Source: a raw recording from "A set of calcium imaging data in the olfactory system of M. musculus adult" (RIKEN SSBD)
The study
In vivo two-photon GCaMP imaging of the adult mouse olfactory system, from sensory neurons to mitral/tufted cells, comparing activity during nasal airflow (natural breathing, artificial sniffing or continuous flow) and during odors at several dilutions.

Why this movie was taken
One trial of a series in the olfactory bulb pairing odors with periodic or continuous airflow; here continuous flow replaces sniff pulses (inferred from label), though the odor may be pulsed. The signal is attributed to mitral/tufted cells, probably dendrites in glomeruli (inferred); GCaMP variant not recorded. Both panels show the same 509 x 24 µm strip, 0.66 µm per pixel, enlarged 3x. Top: fluorescence (gray). Bottom: dF/F against the 47-52 s mean, 4 µm blur: black no change, red +30%, yellow +80%, white +150% or more, blue -25%, cyan -50%. 207 frames, 0.106 s apart, each the mean of 3 scans, from 47.0 to 68.8 s of a 76 s recording. Stimulus times are not recorded; onset near 54 s is inferred from sampled trials of the series. No motion or bleaching correction.

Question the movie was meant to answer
Does fluorescence in the strip change around the presumed odor time under continuous airflow, and if so where, when and in which direction?

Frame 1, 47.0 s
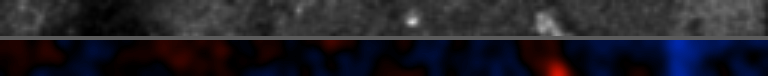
The strip crosses about half a millimetre of olfactory bulb, long enough to span several glomeruli. In each glomerulus, the axons of sensory neurons sharing one odorant receptor release glutamate onto the apical dendrites of mitral and tufted cells. Depolarisation and spikes let calcium into these cells, and GCaMP reports it as brighter fluorescence. Periglomerular, short-axon and granule cells inhibit them, so an odor can also push calcium below its resting level. Sniffing normally delivers odor in pulses, and the airflow itself can drive sensory neurons mechanically. Continuous flow should remove that rhythm, so this trial asks whether the presumed ethyl hexanoate alone still excites or suppresses these cells.

Before the presumed odor, the tissue is near rest. Dim, textured fluorescence fits resting GCaMP in packed dendrites, while two brighter structures, roughly 6–12 µm across, could be small somata or thick processes. A dark gap some tens of micrometres wide is probably a vessel or unlabelled tissue. One focus beside the larger bright structure sits about a quarter above its own baseline mean, and a narrow band farther along sits about 15% below. These could be spontaneous activity, but brain motion can mimic the first at a bright edge, and a single frame cannot decide.

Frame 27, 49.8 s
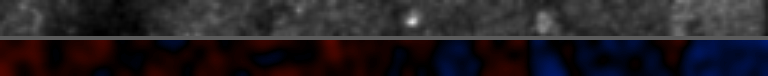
The mitral/tufted-cell processes remain at rest, with no sustained calcium rise or fall anywhere along the strip, as expected before the presumed odor. The two features noted at the start are not lasting states: the focus beside the larger bright structure fades within about a second and ends slightly below its mean, while the depressed band recovers, dips again and finishes near or just above baseline.

The brighter tissue beyond that band, possibly one glomerulus, swings as a block up to about 10% above and below its mean, with peaks roughly 0.7 s apart. Shared synaptic drive and inhibition could make dendrites in one glomerulus fluctuate together, perhaps paced by pulse or breathing. The smaller bright structure holds its place to within a fraction of a micrometre, and the tail of the larger one does not follow these swings, so sideways movement is an unlikely cause; a small shift in depth is not excluded. An odor response would have to be larger or more lasting than these swings.

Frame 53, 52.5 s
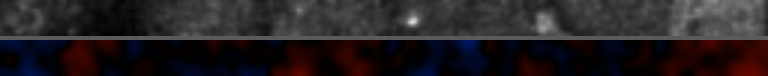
The mitral/tufted-cell processes are still at rest before the presumed odor, and no part of the strip settles into a higher or lower calcium level. The bright tissue past the larger bright structure keeps swinging as a block: its border brightens to about 15–20% above the mean near 51.6 s, border and patch fall about 10–17% below half a second later, and both are weakly positive again by 52.5 s.

Shared synaptic input could synchronise dendrites in one glomerulus. At 51.6 s the border brightens while the interior is still flat, but the interior follows about 0.1 s later and the smaller bright structure does not shift, so sideways movement is not required; the border may simply be a more excitable dendrite or bundle, or tissue moving slightly in depth. The tissue between the two bright structures also rises weakly at 51.6 s and loses that rise by 52.1 s, so it too shows no lasting response.

At the opposite end, a ring about 15–20 µm across persists. It is possibly a tufted-cell soma with GCaMP excluded from its nucleus, and its calcium signal merely fluctuates.

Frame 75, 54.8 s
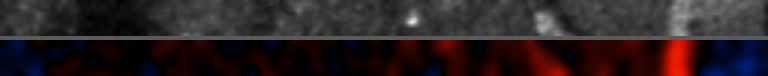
The mitral/tufted-cell processes at the border of the bright tissue past the larger bright structure now show the first candidate odor response. Calcium there sits slightly below its mean at 54.4 s, then jumps to about 30% above it by 54.8 s, in a band about 15–20 µm wide crossing the whole strip. The timing fits the presumed onset near 54 s. Glutamate from sensory axons could produce such a rise if it drives this dendrite or bundle. The adjoining tissue is about 6% below its mean, still within its earlier swings, so it need not be inhibited.

Unlike the earlier border swing, the rise is a clear brightening of the band itself, and the dark spot beside it barely moves, which argues against a sideways shift. A shift in depth remains possible, because the tail of the larger bright structure reappears as its signal rises. Persistence will help decide. Weak, widespread brightening at 54.1 s has largely gone by 54.4 s, so it is no sustained response.

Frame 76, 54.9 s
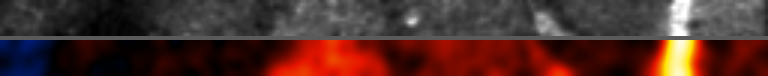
The odor response now looks real and has recruited a second site. Within about 0.1 s, calcium in the band past the larger bright structure climbs from roughly 30% to well over 100% above its mean. The two bright structures change far less, so a depth shift alone is unlikely. Strong, nearly synchronous glutamate input, probably with a burst of spikes, could load this dendrite or bundle so quickly.

Between the dark gap and the smaller bright structure, a patch up to about 80 µm wide goes from near baseline to about 25–40% above it. That width suits one glomerulus, so many mitral/tufted tufts sharing a receptor input are probably being excited together, about 0.1 s later and more weakly than the band.

Tissue between the bright structures is weakly raised, by about 15%, though some movement or out-of-focus light may contribute. Tissue beyond the band turns positive by about 10%, weakening my earlier suggestion that it might receive inhibition. The far opposite end slips to about 6% below baseline, just past its earlier fluctuations, so a fall may be starting there too.

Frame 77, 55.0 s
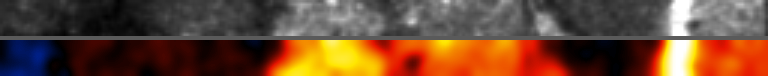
The odor now excites several neighbouring groups of mitral/tufted processes, probably in separate glomeruli, while others stay quiet. In about 0.1 s, calcium in the 80 µm patch more than doubles its rise to roughly 65–85% above baseline. The tissue between the two bright structures jumps to about 40–65%, and the tissue beyond the band to about 30–50%. The band still leads, with its core at or beyond the top of the scale. These staggered starts could reflect different receptor sensitivities as odor concentration builds.

About 60 µm of tissue between the larger bright structure and the band stays near baseline, so neither general brightening nor simple movement explains the rise. The smaller bright structure also gains no more light than the neuropil around it, and may be a cell not driven by this odor. My earlier caution about tissue between the bright structures now looks excessive.

The far opposite end keeps falling, to about 8% below baseline. It was within its normal range until about 54.8 s, so its decline starts together with the excitation, as expected if the odor suppresses these cells or removes their resting drive.

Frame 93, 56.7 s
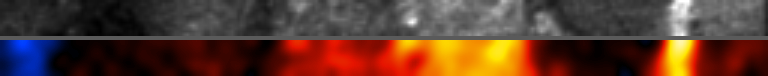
The odor response is pulsing: the excited glomeruli fill and partly empty every 0.6 s. Between the two bright structures, calcium peaks at about 130% above baseline at 55.3 s and near 145% at 55.8 and 56.4 s, with troughs near 70% between and again at 56.7 s. The 80 µm patch and the tissue beyond the band rise and fall with it. The band saturates the scale at first, then steps down and joins the same rhythm, from about 125% at 56.3 s to 80% at 56.6 s; adaptation of receptor input could explain the falling envelope.

Receptor input therefore arrives in volleys despite continuous airflow. In rats, continuous nasal airflow imposes no respiratory rhythm on the bulb [PMC3027679]. In this series' periodic-airflow trials a 0.6 s rhythm runs before and during odor, whereas here it was absent before odor, so an odor supply pulsed at that interval is more likely than breathing.

At the far end, calcium drops by about 15% within half a second of onset, then stays near that level, about 25% low at its deepest, without pulsing. A step locked to odor onset fits suppression better than drift. Other imaging work found that overt suppression in mitral/tufted cells usually accompanies reduced glutamate input [PMC8059884], so lost excitation competes with lateral inhibition as the cause.

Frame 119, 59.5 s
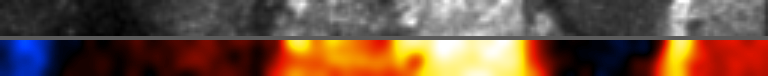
The odor response is sustained and strictly rhythmic. Between the two bright structures, calcium peaks at about 57.1, 57.6, 58.2, 58.9 and 59.4 s, swinging from 65–75% to 130–145% above baseline. The 80 µm patch (about 20 to 60–65%) and the tissue beyond the band (under 10 to about 40%) keep the same 0.6 s interval, so these glomeruli probably share one periodic input, with little further adaptation.

The band has come down to the same kind of pulsing, from about 60–70% to 100–115%, so the drive continues there and a single opening burst does not explain its response. It and the tissue beyond it run some 0.05–0.07 s ahead of the other two groups, perhaps because their receptors reach threshold earlier in each volley.

The tissue before the 80 µm patch also pulses weakly, to about 15–20% in every cycle, so it probably receives faint input from the same volleys. At the far end, calcium stays about 14–19% below baseline overall, and about 25% low at its deepest, without pulsing. Lateral inhibition or withdrawal of resting drive would fit. The tissue before the band stays near baseline.

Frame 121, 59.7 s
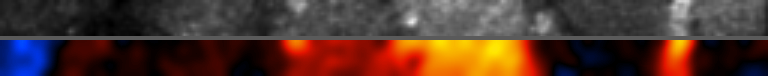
The active glomeruli drop together into another trough, on schedule 0.6 s after the last. Within about 0.2 s calcium in the tissue between the two bright structures falls from about 125% to 65% above baseline, and in the 80 µm patch from about 55% to 20%. The tissue beyond the band falls from about 25% to nearly zero, while the band slips from about 85% to 50%.

Excitatory input has probably paused between volleys, perhaps helped by recurrent inhibition, letting pumps and exchangers clear calcium. The fall is as fast as in earlier pulses, about 60 percentage points in 0.2 s, so nothing new stops the drive here. The emptied tissue beyond the band seems driven mainly by pulses, whereas the others keep a residual load because each new volley arrives before clearance is complete. The steady far-end depression and near-baseline tissue before the band argue against defocus. A trough this well timed is more likely part of the rhythm than odor offset, though only the next volley can settle that.

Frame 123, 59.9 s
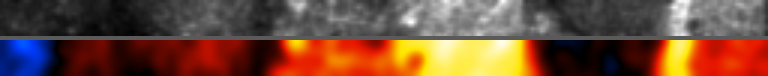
The odor drive returns, so the drop at 59.7 s was another trough rather than odor offset. Within about 0.2 s, and mostly in the second half, calcium in the tissue between the two bright structures climbs from about 65% to 110% above baseline. The 80 µm patch rises from about 20% to 40%, and the tissue beyond the band from near zero to about 30%. The band regains about 95%.

These groups refill together about as fast as they emptied, probably because a renewed volley of receptor-axon glutamate reaches several glomeruli at once. The volley keeps the 0.6 s interval, which matches the artificial-sniff interval of this series' periodic trials; a pulsed odor supply is therefore a likelier pacemaker than the animal's breathing, although respiration is not recorded.

The tissue before the 80 µm patch also rises to about 15%, as in earlier pulses, so it probably receives weak input from the same volleys; scattered light could contribute. The far end stays depressed and the tissue before the band near baseline, again arguing against general movement.

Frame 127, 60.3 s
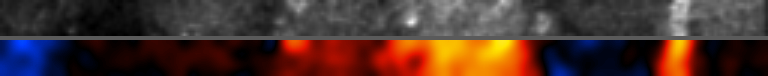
The active glomeruli complete another pulse: calcium peaks about 60.0 s and then drains into a new trough. By 60.3 s it has fallen from about 130% to 60% above baseline between the two bright structures, from about 60% to 17% in the 80 µm patch, and from about 30% to near zero beyond the band. The band slips from about 100% to 55%. Peaks near 59.4 and 60.0 s, and troughs near 59.7 and 60.3 s, keep the 0.6 s rhythm. Receptor input therefore probably still arrives in volleys, with clearance between them.

The tissue before the band dips by only about 5% below baseline near 60.2 s as its neighbours empty, and is already recovering by 60.3 s. Delayed lateral inhibition could do this, but so small a change could also be lost scattered light or slight movement. The far end stays depressed without following the pulse.

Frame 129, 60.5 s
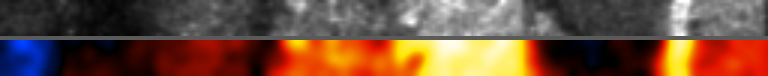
A new volley of receptor input refills the active glomeruli on time, so the 0.6 s rhythm continues. From 60.3 to 60.5 s, mitral/tufted calcium climbs from about 60% to 120% above baseline between the two bright structures, from near zero to about 30% beyond the band, and from about 55% to 100% in the band.

The groups do not start quite together. By 60.4 s the band and the tissue beyond it are nearly halfway up, the tissue between the bright structures has made about a fifth of its climb, and the 80 µm patch has scarcely begun; it jumps from about 20% to 47% only in the next 0.1 s. Across the pulses so far, the band and the tissue beyond it run about 0.05–0.07 s ahead of the other two, which keep step with each other. Earlier or stronger receptor volleys could give the band this lead, which it also had at odor onset.

The tissue before the band returns to near baseline as its neighbours fill. This in-phase recovery favours scattered light, weak shared input or movement over my suggested delayed inhibition. The far end stays depressed without pulsing.

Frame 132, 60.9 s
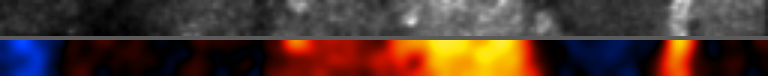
The active glomeruli complete another pulse, with calcium peaking near 60.6–60.7 s and then draining as receptor drive probably pauses. After peaks near 59.4 and 60.0 s, this keeps the rhythm at one pulse per 0.6 s.

The sites do not empty alike. Between the two bright structures, mitral/tufted calcium still climbs to near 140% above baseline at 60.7 s, then falls to about 75% by 60.9 s. Beyond the band, calcium is already level or slipping at 60.7 s, halves by 60.8 s and is near zero by 60.9 s. Earlier, weaker or briefer input could end sooner there, while the heavily loaded glomerulus clears more slowly or keeps some drive. The 80 µm patch falls from about 53% to 20%, and the band from about 100% to 55%.

The tissue before the band dips about 5% below baseline again, starting while its strongest neighbour is still high. Delayed inhibition could do this, but the dip is small and follows the faster neighbours, the band and the tissue beyond it, so scattered light, weak shared input or movement would serve as well. The far end stays depressed.

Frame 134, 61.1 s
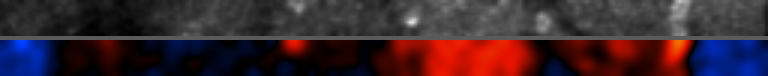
The odor drive has probably stopped, because calcium drains through the level where each earlier trough turned, just when the next refill should be starting. Between the two bright structures, mitral/tufted calcium falls from about 75% to 30% above baseline, where no earlier trough in the pulsing went below about 60%. Most of the 80 µm patch falls from about 20% to near zero, and the band from about 55% to 30%. Pumps and exchangers are probably clearing the residual load; a late volley remains possible.

Tissue beyond the band goes further, from near baseline to about 13% below it in 0.2 s. Loss of drive with inhibition outlasting it would fit. Meanwhile tissue before the band climbs from about 5% below baseline to about 10% above, perhaps an off-response or release from inhibition. The larger bright structure beside it keeps its place and its tail does not reappear, so movement is a weaker explanation. A repeat trial of the same odor also shows a brief rise here about half a second after its last peak. The far end stays depressed.

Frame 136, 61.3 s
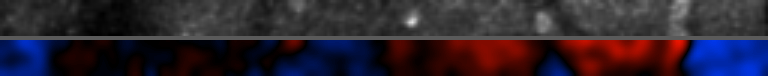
The odor drive now looks over: the active glomeruli drain for another 0.2 s with no refill at the time the next peak was due. Between the two bright structures, mitral/tufted calcium falls from about 30% to 10% above baseline, nearest baseline beside the smaller structure. Most of the drop comes in the first 0.1 s and the rest more slowly, as expected when calcium clearance and GCaMP unbinding follow lost input. The band slips to about 13%.

Some processes now undershoot. Calcium reaches about 5% below baseline in the 80 µm patch, and about 15–20% below beyond the band. Lingering inhibition, or resting drive that has not yet recovered, could do this.

Tissue before the band instead rises patchily to about 15%, over 20% in places, perhaps an off-response. Cells beside bulb glomeruli are known to fire calcium transients at odor offset [PMC3578271]. The larger bright structure holds position, but a depth shift remains possible.

The far end makes its first recovery step, from about 18% to 11% below baseline between 61.0 and 61.3 s. Its suppression thus begins to lift as the excitation ends, which ties it to the odor.

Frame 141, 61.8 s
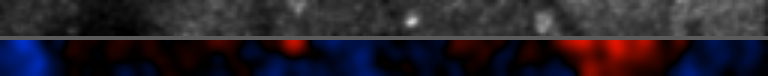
The glomeruli that responded to odor settle back to rest, and with no refill about a second after the last peak, the drive has almost certainly ended. Between the two bright structures, mitral/tufted calcium loses its remaining 10% mostly by 61.5 s and then flickers around baseline. The band drains from about 13% to baseline.

Beyond the band, calcium recovers from about 18% to 4% below baseline, mostly between 61.5 and 61.7 s. Fading inhibition or returning resting input could do this. This patch made half-second dips before the odor too, but only to about 12% below its mean, so the deeper undershoot may include an odor after-effect.

Tissue before the band stays raised, at about 15%, and up to 25% in places. Because it no longer mirrors its neighbour, one shared movement explains it less well; an off-response or rebound excitation is possible, but a local depth shift is not excluded. The far end stays at its partly recovered level, about 11% below baseline, as if suppression lifts in stages.

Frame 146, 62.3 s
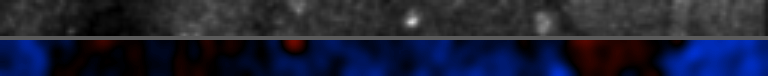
The odor-driven glomeruli slip slightly below resting calcium, without a new volley of receptor input. Between the two bright structures, and in most of the 80 µm patch, mitral/tufted calcium now sits about 5–8% below baseline. A weak after-inhibition or reduced resting drive could do this, but slow bleaching or drift would look similar.

Beyond the band, calcium sinks again from about 4% to 15% below baseline, mostly by 62.1–62.2 s, and the band falls with it to about 10–13% below. The recovery I described at 61.8 s was therefore transient. Lingering inhibition interrupted by returning input is possible, on top of swings like those before the odor.

Tissue before the band loses most of its rise, from about 14% to 4%, chiefly by 62.1 s, so any off-response lasted about a second. It falls together with the tissue beyond the band, with no sideways shift of the bright structures. The far end holds at about 10% below baseline.

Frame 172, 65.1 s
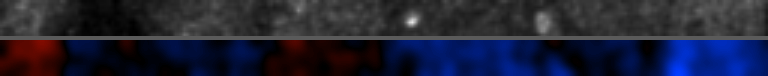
The far-end tissue finally leaves its long depression, while the odor-driven glomeruli stay without a new volley. Far-end mitral/tufted calcium recovers from roughly 10% below baseline to near it between 62.6 and 62.8 s, about two seconds after the last odor peak. It then fluctuates between baseline and about 10% above, where it stands at 65.1 s. With onset, first easing and recovery all timed to the odor, suppression explains the depression far better than bleaching or drift, and a repeat trial of the same odor shows the same course. The ring-like profile there also becomes clearer as its signal returns, so a small depth shift is still possible.

Between the two bright structures, calcium mostly holds 5–10% below baseline. A return to about baseline at 63.3 s is gone by 63.6 s, too brief to count as renewed odor drive. The band stays about 17–24% below, and the tissue beyond it swings between about 10 and 23% below, so this deficit now outlasts the earlier half-second dips. Reduced resting input or lingering inhibition could sustain it, as could a local depth shift. Tissue before the band loses its last rise by 62.8 s.

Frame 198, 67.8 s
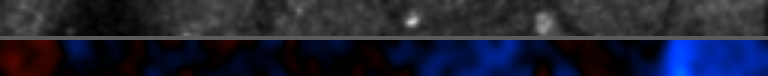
The glomeruli stay without odor drive, but the tissue that responded past the larger bright structure has not regained its resting level. In the band, which responded most abruptly, mitral/tufted calcium stays about 16–26% below baseline, seven seconds after its last peak. Lingering inhibition or reduced resting input could hold it there. Uniform bleaching fits poorly because the 80 µm patch is back at baseline, but a slow local depth shift remains possible.

Tissue beyond the band is also low on average, by about 10–13%, with swings on top: its calcium climbs to within about 5% of baseline at 65.8, 66.5 and 67.4 s and sinks to roughly 15–20% below between. The band ripples in step. These swings, about 0.8 s apart, resemble those before the odor and are slower than the 0.6 s odor pulses, so they probably reflect ongoing activity or breathing-linked movement.

Far-end calcium also fluctuates, from baseline to about 13% above, with highs near those same times, which weakens a pure rebound reading and favours a shared rhythm or movement. Between the bright structures, calcium mostly stays about 10% low, apart from a brief return to baseline at 65.5 s.

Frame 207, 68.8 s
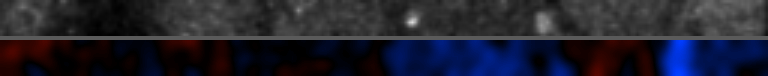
The odor-driven glomeruli end the movie without renewed drive, but a weak, slower rhythm continues. Beyond the band, mitral/tufted calcium comes to about 4–5% below baseline at 68.1–68.2 s, sinks to about 18% below by 68.6 s and is recovering at 68.8 s. With earlier highs at 66.5 and 67.4 s, its swings are about 0.8 s apart. That is longer than the 0.6 s odor pulses and close to the pace before the odor, so breathing or another ongoing rhythm, through input or brain movement, may pace these swings, but it need not have paced the odor response.

Tissue before the band also peaks at 68.1–68.2 s, at about 10% above baseline, and the far end peaks at the same time, then falls to baseline by 68.4 s. Far-end calcium is thus not locked in a lasting rebound. The band stays about 20–26% below baseline throughout, and tissue between the bright structures about 10% below; persistent inhibition, lower resting input or a local depth shift could explain these deficits.

Overall, the presumed odor evoked ten pulses of excitation in selected glomeruli from about 54.8 to 61 s, with one region at the far end suppressed over the same time.

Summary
In each olfactory glomerulus, sensory axons sharing one receptor excite mitral/tufted dendrites. Calcium entry brightens GCaMP, and local interneurons can oppose it. From 47 to 54.7 s the tissue stayed near rest, with only brief, unsustained swings. At about 54.8 s calcium jumped in a band 15–20 µm wide, passing 100% above baseline by 54.9 s. Within about 0.2 s an 80 µm patch, the tissue between the two bright structures and the tissue beyond the band had joined. These are probably separate glomeruli.

Their calcium then rose and fell in ten pulses 0.60 s apart, probably as receptor input arrived in volleys with clearance between them. After a last peak near 60.6–60.7 s, no volley refilled them, and most calcium drained by about 61.5 s. Tissue before the band ignored the odor but rose about 15% for a second after it. The far end fell about 15% as the excitation began, eased as it ended, and recovered by 62.8 s. The band ended 20–25% low.

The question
Yes, in both directions. Fluorescence clearly rises around the presumed odor time: the band starts by 54.8 s, and 55.0 s shows at least three further regions excited while tissue before the band stays near baseline. The 60.3 s frame shows a trough that still holds residual calcium, and 61.3 s shows the drive ending. The selective, repeated pattern makes general movement or brightening an unlikely cause.

Fluorescence also falls at the far end. It was at its normal level until about 54.8 s, stepped down within half a second, and began to lift within about 0.3 s of the drive ending. A repeat trial of the same odor label shows the same excitation, the same far-end fall and a similar late deficit in the band. Stimulus times, a blank trial and certain odor identity are still missing, so odor is the probable cause rather than a proven one.

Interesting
1. Active glomeruli pulsed every 0.60 s despite continuous airflow. This rhythm was absent before and after the odor, when weaker swings came about 0.7–0.8 s apart. The repeat trial pulsed at the same interval, and trials with periodic airflow show the 0.6 s rhythm throughout. In rats, continuous nasal airflow evoked no slow rhythm [PMC3027679]. Pulsed odor delivery is therefore the likeliest pacemaker, and breathing a less likely one. I am confident of the rhythm, moderately so of its source. Recording odor-valve timing and respiration would test this.

2. Glomeruli weighted the odor differently over time. From first to last pulse, peaks fell from about 89% to 53% in the 80 µm patch, from above 150% to about 100% in the band and from about 48% to 32% beyond it, while the tissue between the bright structures held at 130–145%. The repeat trial shows the same division. Receptor affinity, adaptation or inhibition could differ. I am confident of the pattern, not its cause. Imaging sensory axons at several dilutions would separate input from bulb processing.

3. The far end stayed about 17% low, and 25% at its deepest, throughout the response without pulsing. It also fell in each of five other trials of the series I compared, across both odor labels and airflow modes, and in the periodic trials each air cycle swung its calcium before the odor. The odor may therefore remove an airflow-driven or resting drive. Overt mitral/tufted suppression usually accompanies reduced glutamate input [PMC8059884], so lost input competes with lateral inhibition. I am fairly confident that the suppression is real, less so of the mechanism. Imaging glutamate and calcium together, then blocking GABA receptors, would separate the two.

